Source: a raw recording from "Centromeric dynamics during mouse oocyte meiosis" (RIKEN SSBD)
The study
A collection of confocal time-lapses of mouse oocytes in meiosis, on SUMO, PIAS ligases, Sgo2 and PP2A at centromeres, and on centromeric cohesion.

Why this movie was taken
It is one of several recordings of oocytes expressing dominant-negative PIAS tethered to kinetochores through CENP-C and a Rec8 fragment. By its name, the fragment here is non-cleavable (mNeonGreen-PIAS(dn)-Rec8f(nc)-CENP-C); sister recordings use a cleavable one, apparently for comparison. Left panel: fluorescence, a maximum projection of 10 planes 2.6 µm apart; green is mNeonGreen on the fusion, magenta is H2B-mCherry (chromosomes). Right panel: transmitted light, middle plane only. The field is 30 µm wide (0.119 µm per pixel), with 147 frames about 6.02 min apart, 0 to 879 min. The stage at the first frame is not recorded. Jumps of the whole field are probably re-centring on the chromosomes. Images are smoothed, gamma 0.8, with one fixed contrast per channel, so a weak channel can show mostly background; bleaching is uncorrected. Projection hides depth. The recording was not chosen for what it shows and may be uneventful.

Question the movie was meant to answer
With the non-cleavable tether, how do the fusion signal and the chromosomes behave over time in the oocyte? (Inferred from the record.)

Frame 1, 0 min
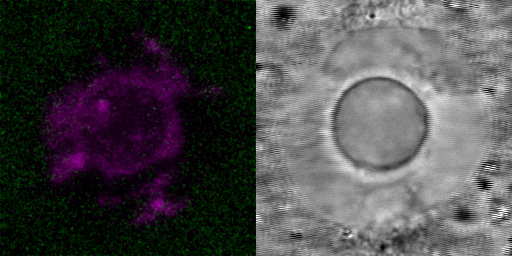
This is a fully formed mouse oocyte nucleus, the germinal vesicle, still in prophase I arrest. Transmitted light shows an intact nucleus, its faint envelope enclosing smooth nucleoplasm that excludes the granular cytoplasm, with a single large nucleolus about 11 µm across. H2B-mCherry marks decondensed chromatin wrapping the nucleolus as a shell, with denser clumps that are probably heterochromatin and strands reaching into the nucleoplasm. A nucleolus ringed like this resembles the "surrounded nucleolus" state that, in other work, goes with competence to mature.

When arrest lifts, CDK1 activity normally dissolves the envelope, the chromosomes condense into bivalents, and a spindle aligns them. Separase then cleaves Rec8 cohesin along the arms, separating homologs, while Sgo2-PP2A protects centromeric Rec8 so that sister chromatids stay paired until meiosis II.

The fusion uses CENP-C to bring dominant-negative PIAS to kinetochores, where it should interfere with local SUMO ligation. With a cleavable Rec8 linker, separase could release PIAS at anaphase I; the non-cleavable linker should keep it there, testing whether its persistence matters. So far mNeonGreen gives only scattered speckle with no convincing centromeric foci, so the fusion is probably scarce or not yet expressed.

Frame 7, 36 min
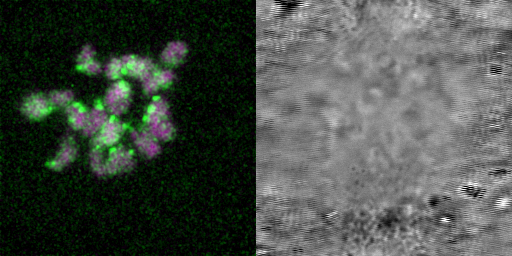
The oocyte has resumed meiosis. Within the first 6 min the nuclear envelope and nucleolar outline vanish and the H2B shell collapses inward, fitting CDK1-driven envelope breakdown and nucleolar disassembly. So the oocyte was on the verge of breakdown at 0 min, not stably arrested. Chromatin then condenses, and by 36 min it has resolved into separate, compact bodies, probably bivalents, still scattered with no metaphase plate.

mNeonGreen foci emerge at 12 min, are bright by 18 min and end up mostly at chromosome edges and tips, as expected for telocentric mouse centromeres bound through CENP-C. This speed suggests that existing cytoplasmic fusion, too dilute to see, gained access once the envelope opened. That makes "not yet expressed" unlikely, though cell-cycle-regulated CENP-C binding could contribute. Fainter fusion signal also coats chromosome arms. Bleed-through is unlikely, since bright H2B carried no such signal at 6 min, so PIAS(dn) may not be confined to kinetochores.

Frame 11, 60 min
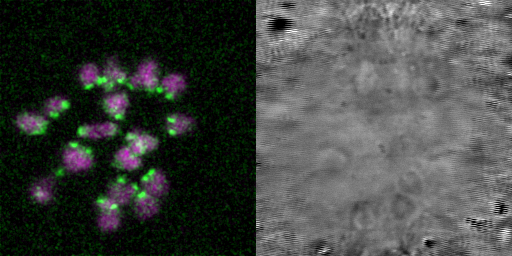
The oocyte is spreading its chromosomes apart, an early prometaphase step that probably makes each bivalent accessible to microtubules. The group widens from about 16 to 21 µm along one axis, and clumps resolve into some 17 bodies, compatible with the 20 expected bivalents given overlap in projection.

As they separate, the chromosomes also reorient. At 36 min centromeres pointed in mixed directions; by 60 min most peripheral chromosomes turn their mNeonGreen foci inward and their arms outward. In other mouse oocyte work, a microtubule ball pushes chromosomes to its surface at this stage, with kinetochores facing in. That probably explains this layout, although microtubules are unlabelled. Several bodies carry two foci on the same side, presumably homologous centromeres not yet bioriented.

The fusion's arm coat fades while the foci stay bright, so PIAS(dn) is becoming more centromere-restricted. Bleaching could contribute to the dimming, but the persistent foci argue against bleaching alone.

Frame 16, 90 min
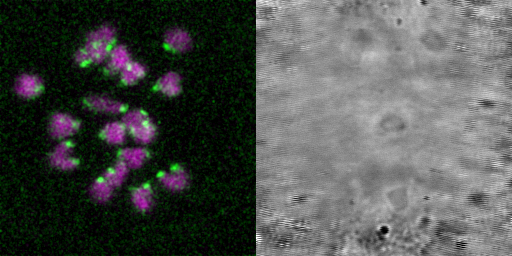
The oocyte is still in early prometaphase and hasn't started to gather its chromosomes into a plate. About 17 H2B bodies remain dispersed over some 20 to 22 µm, moving individually. One bivalent at the edge draws steadily away from its neighbours, its mNeonGreen focus still facing inward. Most peripheral chromosomes keep this polarity, so it is a sustained arrangement, consistent with the microtubule ball suggested earlier. Only some bodies have faint outlines in the transmitted mid-plane, so the group also spans depth, which projection flattens.

Near the centre, one bivalent stays rod-shaped, about 5 µm long, with foci at opposite ends that vary in brightness. Opposing pull on homologous centromeres could stretch it, but orientation alone could explain the shape. Most others show no such opposed foci, fitting the slow biorientation known in mouse oocytes.

PIAS(dn) stays at centromeres without obvious loss. This doesn't yet test the non-cleavable linker, since separase normally acts at anaphase.

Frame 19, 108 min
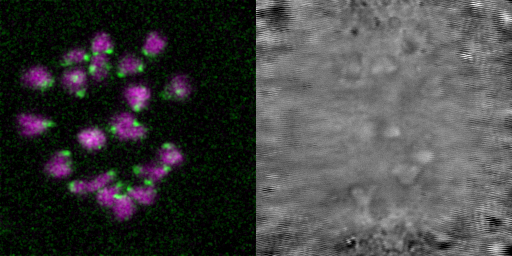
The oocyte is still in prometaphase, and its chromosomes are settling into a more hollow arrangement rather than a plate. The upper clump of bivalents opens out, mainly after 96 min, and the lower ones gather into a crowded arc, leaving the middle sparse. The overall spread stays near 20 to 22 µm, so outward expansion has levelled off and the edge bivalent no longer recedes. Most outer centromeres still face inward, as a microtubule ball carrying chromosomes on its surface would predict. About 19 H2B bodies can now be distinguished, close to the expected 20.

Individual attachments look provisional. The central rod with opposed foci shortens by 96 min beside its neighbours and can't be followed confidently afterward, so it was probably not stably bioriented. Another elongated body, with foci about 4 to 5 µm apart, appears in the lower arc at 102 to 108 min. It may be a newly stretched bivalent, or two overlapping ones.

PIAS(dn) remains on centromeres, without obvious loss.

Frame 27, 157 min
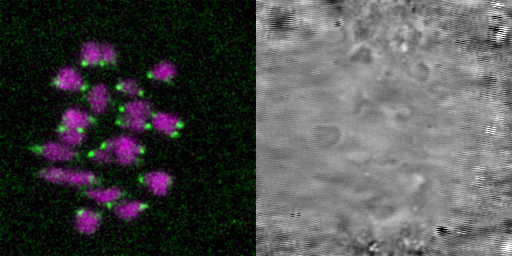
The oocyte is replacing its hollow chromosome arrangement with a broad, loose band, probably as the microtubule ball becomes a bipolar spindle. Along one axis the chromosome group narrows from about 20 µm at 126 min to 15 µm at 138 min and 13 µm at 151 min, while staying about 22 to 24 µm long across it. It widens again to about 17 µm within the next 6 min, so this is not yet a tight metaphase plate. In other mouse oocyte work, chromosomes move along the surface of the ball to the rim of the future equator before spindle elongation stretches them (PMC12457643), which would explain this order.

The inward-facing polarity breaks down as well. From 132 min, several bivalents lie along the narrowing axis with PIAS(dn) foci at opposite ends, some stretched to about 5 to 6 µm. Homologous centromeres are probably being pulled toward opposite poles while chiasmata and arm cohesion hold them together. The rod in the lower arc persists at 114 min, favouring a stretched bivalent over a chance overlap. Others still have off-axis or same-side foci, so biorientation appears incomplete.

No homologs visibly separate, and the fusion stays at centromeres, so the non-cleavable linker remains untested.

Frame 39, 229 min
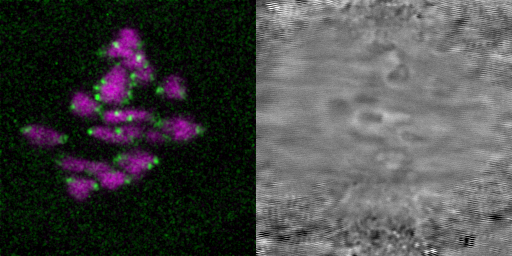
The oocyte is still in prometaphase and keeps reworking its attachments without forming a plate. The loose band was only transient. Most bivalents crowd within about 13 µm along the presumed spindle axis at 181 min, apart from a few outliers, but the group spreads to about 20 to 22 µm by 193 to 205 min and is still about 21 µm long at 229 min. Between 217 and 229 min the scattered bivalents on one side close together, although rotation within the projected depth could add to this.

Meanwhile more bivalents align in parallel, many drawn out 5 to 6 µm with PIAS(dn) foci toward opposite ends. One such bivalent lies well off toward a presumptive pole at 229 min, so axial stretching doesn't guarantee a place at the equator. Pulling forces are probably still unbalanced, consistent with the slow alignment typical of mouse oocytes; an effect of PIAS(dn) can't be judged without a control.

Centromeres retain the fusion, perhaps slightly dimmer, and no homologs clearly separate.

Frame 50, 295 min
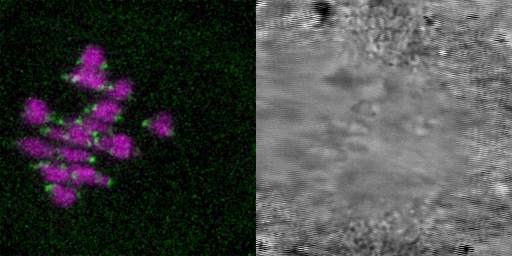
The oocyte now brings most bivalents into a rough metaphase-like column, but can't hold it. At 241 min most lie side by side within about 9 to 10 µm along the presumed spindle axis, many with PIAS(dn) foci toward opposite ends, while a few remain outside. By 295 min the column has loosened, with parts about 14 µm deep.

Individual bivalents trade places. One far out on one side appears to move back and rejoin the group between 241 and 283 min, while another leaves the same flank by about 3 µm around 253 to 265 min and stays out. One on the opposite side remains 9 to 10 µm off-centre throughout. Kinetochore attachments are probably still being corrected, which is plausible at about 5 h after envelope breakdown.

Homologs still don't separate, so the linker remains untested. Centromeric foci look dimmer, through bleaching or gradual loss of fusion; these frames can't distinguish them.

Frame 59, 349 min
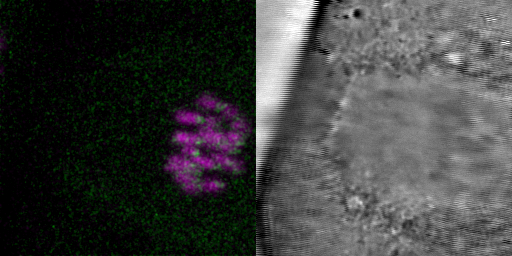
The oocyte gathers its last bivalents and then enters anaphase I. Through 337 min the group shortens across the presumed spindle axis from about 19 to 16-17 µm as gaps close. The outlying bivalent stays apart until about 331 min, then closes most of its gap by 337 min with PIAS(dn) foci at opposite ends, suggesting biorientation and late congression, though rotation in depth could contribute. It is still off the main group, but mouse oocytes are known to tolerate a few misaligned bivalents (PMC3898714).

By 343 min the homologs have separated. Two sets of short chromosome bodies lie roughly 18 µm apart with empty space between them, each still spread broadly across the axis, so the sets parted within one 6 min interval at about 1 µm/min or more each. PIAS(dn) foci sit at the poleward ends of many retained bodies, as expected when kinetochores lead and arms trail. Loss of the opposed-focus form fits separase cutting arm cohesin, although no marker here reports cleavage. One body at the poleward edge runs ahead of its set.

By 349 min the retained set has packed into about 10 by 12 µm, and its partner is only a trace beyond the oocyte margin, where a polar body would form. Centromeres still carry the fusion through separation, but dimmer than in prometaphase.

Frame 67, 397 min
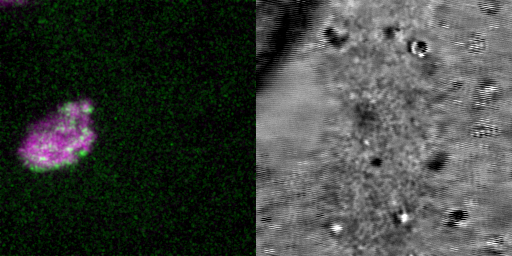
The oocyte finishes anaphase I by gathering its retained set of homologs at the inner spindle pole. Individual rods are still visible at 355 min, but by 367 min they have merged into a disc about 8 µm across, at the deep end of the granule-free spindle zone. PIAS(dn) foci line its inward-facing edge, so kinetochores lead and arms trail, as they did when the sets first parted.

At 391 min a second H2B mass enters the field near the oocyte margin, roughly 18 µm away. It is most likely the partner set in a forming polar body, since two sets separated about 50 min earlier and one moved toward this margin. Cytokinesis itself isn't clear in the transmitted mid-plane.

The retained set becomes bar-like by 391 min, through tilting or reorganisation. Its centromeres still carry the fusion, brighter again as they crowd together, so PIAS(dn) is not stripped off when homologs separate. That is what a non-cleavable linker predicts, but it isn't diagnostic: sister oocytes with the cleavable linker also keep centromeric foci through anaphase I and telophase.

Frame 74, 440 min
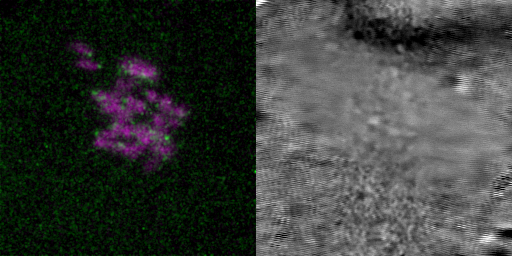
The oocyte appears to be moving directly from telophase I into meiosis II, taking its retained chromosome set apart and beginning to build a new spindle around it. The compact H2B mass is still about 10 µm long at 403 min, opens at one end by 409 min, and scatters fast, reaching about 23-25 µm at 433 min. By 440 min most bodies have regathered into about 11 by 13 µm, still without a plate. The granule-free zone broadens beneath the oocyte margin as this happens, probably reflecting spindle reassembly, though microtubules are unlabelled.

The released bodies are mostly short and lack the stretched, opposed-focus form of earlier bivalents, supporting completed anaphase I. They are probably dyads: two outliers at 440 min each carry PIAS(dn) at one tip, as expected for telocentric chromosomes.

The fusion persists on some centromeres but looks weaker after dispersal. Loss, bleaching and reduced overlap could all contribute, so incomplete retention can't be excluded.

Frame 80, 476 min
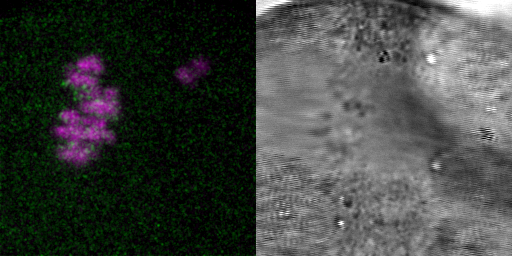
The oocyte is aligning its retained dyads into a loose metaphase II-like plate. The two outliers are gone as separate bodies by 446 min, and by 458 min the cluster has narrowed into a column, about 13 µm long and mostly 5 to 8 µm deep at 476 min. It remains staggered and gapped, so alignment is incomplete. Granule-free, faintly streaked cytoplasm flanks both sides, probably a bipolar spindle with its axis across the column. Mouse eggs normally hold here, with CSF blocking the APC/C until fertilization.

A small, dim H2B body enters at 446 min and lies beyond a curved cytoplasmic boundary at 476 min, about 13 µm from the plate's centre, supporting a polar body. Its bearing relative to the plate shifts, perhaps from spindle or oocyte rotation.

Centromeric fusion is still detectable but weak, clearer through 458 min than later. Focus or bleaching could explain this, so PIAS(dn) loss isn't established. Its weakness also leaves sister biorientation unresolved.

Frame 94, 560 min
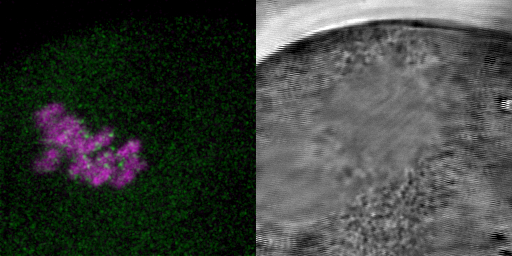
The oocyte stays in a metaphase II-like state and doesn't separate sister chromatids, as expected while CSF restrains the APC/C, although alignment remains imperfect. The retained dyads keep a loose plate about 13 to 14 µm long, but bodies at one end stray along the spindle axis around 488 to 518 min, and another sits off the plate at 560 min. Attachments are probably still being corrected.

Spindle-like streaks run roughly parallel to the oocyte margin at 506 to 518 min. Streaks and plate then tilt together, the plate turning about 20° by 524 to 548 min and about 45° more by 560 min. The overlying margin hardly turns, so the spindle probably rotates relative to the cortex, though oocyte tilt could contribute. The polar-body H2B slips toward the field edge and is last seen there at about 500 min; its absence after that probably means it left the field.

PIAS(dn) foci are clearer again from 518 min, so their earlier weakness wasn't complete loss. Many lie within the plate rather than at its outer edges, compatible with sister centromeres near the equator and arms trailing outward, but pairs aren't resolved.

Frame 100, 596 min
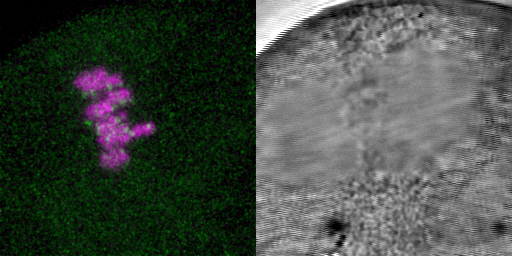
The oocyte holds its metaphase II-like state, but its spindle swings back to lie roughly parallel to the overlying cortex. The plate turns about 45°, mostly from 566 to 578 min, and the spindle-like streaks on both sides turn with it while the oocyte margin hardly moves. The rotation reported up to 560 min was therefore a reversible rocking, not a lasting reorientation. Cortical actin and cytoplasmic flow probably exert such torque, although neither is labelled.

Alignment improves, then slips locally. The stray body merges into the group by 572 min, leaving a column about 12 µm long and mostly 5 µm deep. At 596 min, a short rod projects about 3 µm along the spindle axis, its PIAS(dn) focus near the outer tip. A dyad pulled unevenly toward one pole could explain this; one body doesn't indicate anaphase II.

PIAS(dn) foci persist about 4 h after anaphase I, though their brightness fluctuates between frames. A non-cleavable tether would do this, but sister oocytes with the cleavable tether keep comparable foci just as long, so persistence alone doesn't show that this linker resists separase.

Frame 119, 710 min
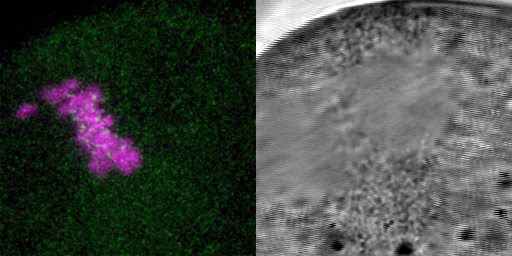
The oocyte keeps most chromosomes in a metaphase II-like plate but fails to hold at least two small ones. At 608 min one body lies about 8 µm from the plate's centre on one flank and another about 10 µm out on the other, toward the cortex. Two are separate again at 632, 650 to 662 and 692 min, usually on opposite flanks but sometimes on the same one. In other frames only one is seen: it is on the cortical flank at 698 min, absent at 704 min and on the other flank at 710 min. So they wander, merge with the plate or leave the imaged depth rather than settle at a pole. The rod noted at 596 min projects until 632 min, then merges with the group. The plate persists, so this isn't anaphase II.

These bodies are only about 2.5 to 3 µm long, smaller than most plate bodies. Some may be single chromatids from premature loss of centromeric cohesion, which cannot biorient normally; but some bodies that dispersed at 433 min looked as small, so badly attached dyads remain possible. Two of three sister oocytes with a cleavable tether also have outliers, so they aren't peculiar to the non-cleavable linker.

The spindle tilts again, plate and streaks turning together about 40° by 644 min and then partly back, while the plate lengthens to 15 µm. Weak fusion foci persist within the plate, but those on the outliers are too faint to identify their centromeres.

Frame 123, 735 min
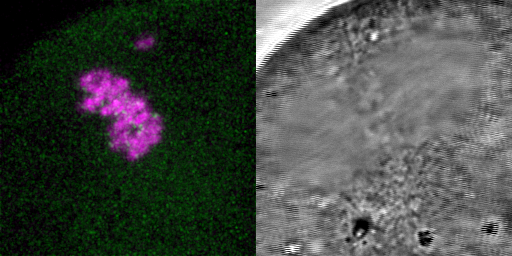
The oocyte holds its metaphase II-like arrest, but small chromosomes still escape the spindle's alignment. One moves outward on one flank, from about 8 to 11 µm from the plate's centre by 716 to 722 min, and is back within about 9 µm at 728 min, so it probably remains attached or is carried by flow around the spindle. By 735 min it is gone there, and a similar small body lies about 9 µm away on the cortical side. One chromosome crossing the spindle would need to travel about 12 µm in 6 min; a second chromosome, with the first rejoining the plate or leaving the imaged depth, seems likelier, especially as focus shifts.

The remaining dyads keep a plate about 12 to 14 µm long. Several rods lie along the spindle axis at 722 min, but sister sets don't separate. One end looks ring-like at 735 min, with weak PIAS(dn) foci inside, probably because it is seen obliquely. Persistent foci fit continued retention; the outliers' identity remains unresolved.

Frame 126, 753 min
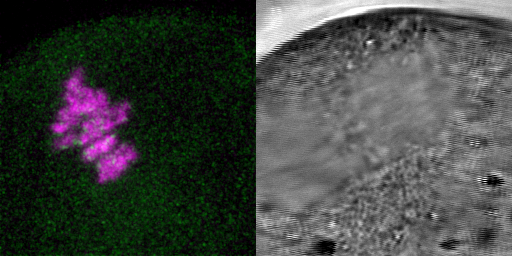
The oocyte stays in metaphase II-like arrest, but its plate loosens while the escaped small chromosome moves farther out toward the presumed pole. That body lies about 9 µm from the plate's centre at 735 min and 13 to 14 µm at 741 and 747 min, at the edge of the granule-free zone. A faint PIAS(dn) focus faces the plate at 747 min; if real, the centromere is turned back toward the equator, so poleward pulling on it is an unlikely cause of the outward move. By 753 min the body is gone, probably out of the imaged depth, as rejoining the plate would mean a very fast return.

The remaining dyads go from a column about 12 µm long to a staggered group 13 to 14 µm long and up to 9 µm deep by 747 min, with rods along the spindle axis and one projecting on the outlier's side. No two sets separate, so this looks like uneven alignment, not anaphase II. Fusion foci remain in the plate, clearest at 747 min.

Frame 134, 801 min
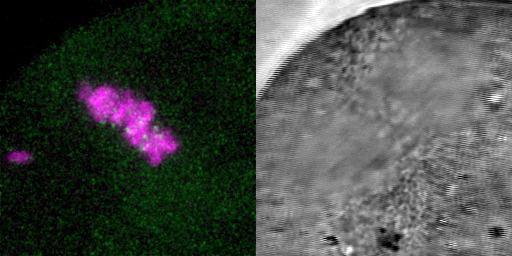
The oocyte remains in metaphase II-like arrest. Its plate tightens again while two small escaped chromosomes wander on and off the spindle. At 759 min the dyads are still splayed as rods along the spindle axis, but by 771 min they have drawn into a column, about 14 to 15 µm long and mostly 5 µm deep at 801 min. The earlier loosening was therefore reversible, not a start of anaphase II.

On the cortical flank, one small body lies about 8 µm from the plate's centre at 759 min, 14 µm at 765 min, 15 to 16 µm at 771 to 777 min and 9 µm again at 783 min. A second is separate on the opposite flank at 765 and 783 min, about 8 µm out. At 789 min the cortical flank is empty and two bodies lie side by side on the opposite flank; by 795 min one of these is 13 µm out and the other touches the plate end. Never seeing more than two favours the cortical body having crossed, though that means about 15 µm in 6 min, and a third chromosome released from the plate isn't excluded. In other work, single chromatids in mouse meiosis I oocytes also travel from one end of the spindle to the other (PMC3898714).

The plate and streaks rock about 20° between 777 and 795 min. Weak PIAS(dn) foci persist within the plate.

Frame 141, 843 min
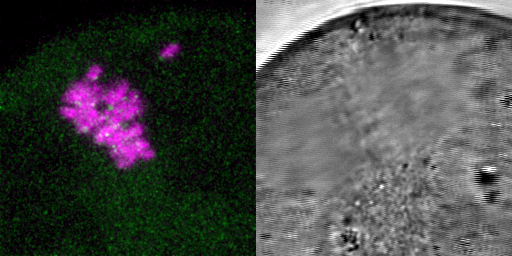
The oocyte remains in metaphase II-like arrest, but one half of its plate loosens while small chromosomes appear on both sides of it in turn. One body closes in from about 13 to 10 µm from the plate's centre by 813 min. At 819 min a similar body lies about 7 µm away, beyond the plate's cortical end, and from 825 min one lies about 10 to 15 µm out on the opposite flank. One chromosome could be skirting the plate between poles, as an unstably attached chromatid might. However, at 825 and 831 min a second small body sits by the plate end, just where the one at 819 min was, so two chromosomes are certainly loose and the crossing isn't proved.

By 819 min rods lie parallel to the spindle axis; the cortical half then opens around a gap, reaching 9 to 10 µm deep at 843 min. Oblique viewing or uneven alignment could explain this; no two sister sets separate. PIAS(dn) foci persist in the plate, including beside the gap.

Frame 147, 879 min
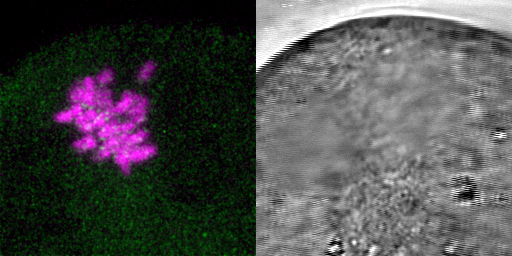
The oocyte ends the recording still in metaphase II-like arrest, with its plate splayed and at least two small chromosomes poorly held. The outlier seems to move in beside the plate's cortical end by 849 to 855 min. Two separate bodies are visible at 867 min, about 7 µm from the plate's centre; at 873 min one lies 12 µm out, and at 879 min about 7 µm. One may still cross between flanks. They could be single chromatids or badly attached dyads.

From 867 min rods part along the spindle axis, and the group deepens from a fairly compact column to about 10 or 11 µm by 879 min. PIAS(dn) foci stay mainly central. In anaphase II centromeres should lead poleward, so this looks more like dyads with arms splayed outward.

Fusion persists nearly 9 h after anaphase I. A non-cleavable tether allows this but isn't shown to be the reason, because cleavable sister oocytes also end with weak centromeric foci, and two of those three also fail to hold every chromosome in the plate.

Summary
This oocyte resumes meiosis and carries its chromosomes into a metaphase II-like arrest. The germinal vesicle is intact at 0 min and gone by 6 min, as expected when CDK1 activates. Chromatin condenses into probable bivalents by 36 min, and PIAS(dn) fusion gathers at centromeres from 12 to 18 min, presumably through CENP-C. Bivalents spread with centromeres facing inward (60 to 108 min), probably on a microtubule ball. They then stretch along a spindle-like axis from about 132 min, as opposing pull works against chiasmata and arm cohesion. Attachments keep being reworked until about 337 min.

Anaphase I is visible at 343 min: one group at 337 min has become two sets about 18 µm apart, with centromeres leading. One set compacts at the inner spindle pole by 367 min; a probable polar-body set appears from 391 min. The retained chromosomes scatter by 433 min and regather into a loose plate by 476 min, without re-forming a nucleus. No sister sets separate to 879 min, consistent with CSF arrest, but alignment remains poor.

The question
With the non-cleavable tether, fusion reaches centromeres quickly, is bright through prometaphase I (157 min), dims before anaphase I, and stays detectable through homolog separation (343 min) and until 879 min. Chromosomes complete meiosis I, so the tether doesn't block it, but they align poorly in meiosis II (608 to 879 min).

Sister recordings limit what this shows. In three non-cleavable oocytes including this one, foci 90 to 150 min after anaphase I keep about 35 to 55% of their contrast shortly before it; in three cleavable ones, about 30 to 55%. The linkers therefore don't visibly differ in retention here, and persistence is not evidence of resistance to separase. Incomplete cleavage, or fresh CENP-C binding by intact fusion, could maintain the signal in both. Outliers also occur in two of the three cleavable oocytes, so misalignment can't be assigned to this linker; an untethered control would be needed to judge PIAS(dn) itself.

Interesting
1. Small chromosomes escape the plate repeatedly from 608 min, with two at once in many frames. They may be single chromatids that lost centromeric cohesion, or poorly attached dyads; they wander between flanks, as single chromatids do in mouse meiosis I (PMC3898714), whereas attachments in normal metaphase II eggs are reported as stable (PMC6680117). I'm confident of the misalignment, not their identity. Chromosome spreads with centromere staining and counts would test this.

2. Homologs separate earlier after nuclear breakdown in the three non-cleavable oocytes (about 5.6 to 6.1 h) than in the three cleavable ones (about 7.1 to 7.9 h). The linker or expression level might change anaphase timing, but numbers are small and recording days differ. Confidence is low. More oocytes imaged side by side, with fusion level measured, would test it.

3. Fusion weakens relative to chromatin: foci start dimming before anaphase I while H2B roughly doubles after meiosis I. Both trends appear in all six oocytes, so they don't report this linker. Fusion exchange, bleaching or continued H2B expression could explain them. FRAP and bleach-corrected focus measurements would help.

4. The meiosis II spindle rocks reversibly: plate and streaks turn together by 20 to 45° (548 to 578 min, later again) while the cortex hardly moves. Actin-driven flow might supply the torque. I'm fairly confident of the motion, not its cause. Labelled tubulin and actin, with actin inhibition, would test it.

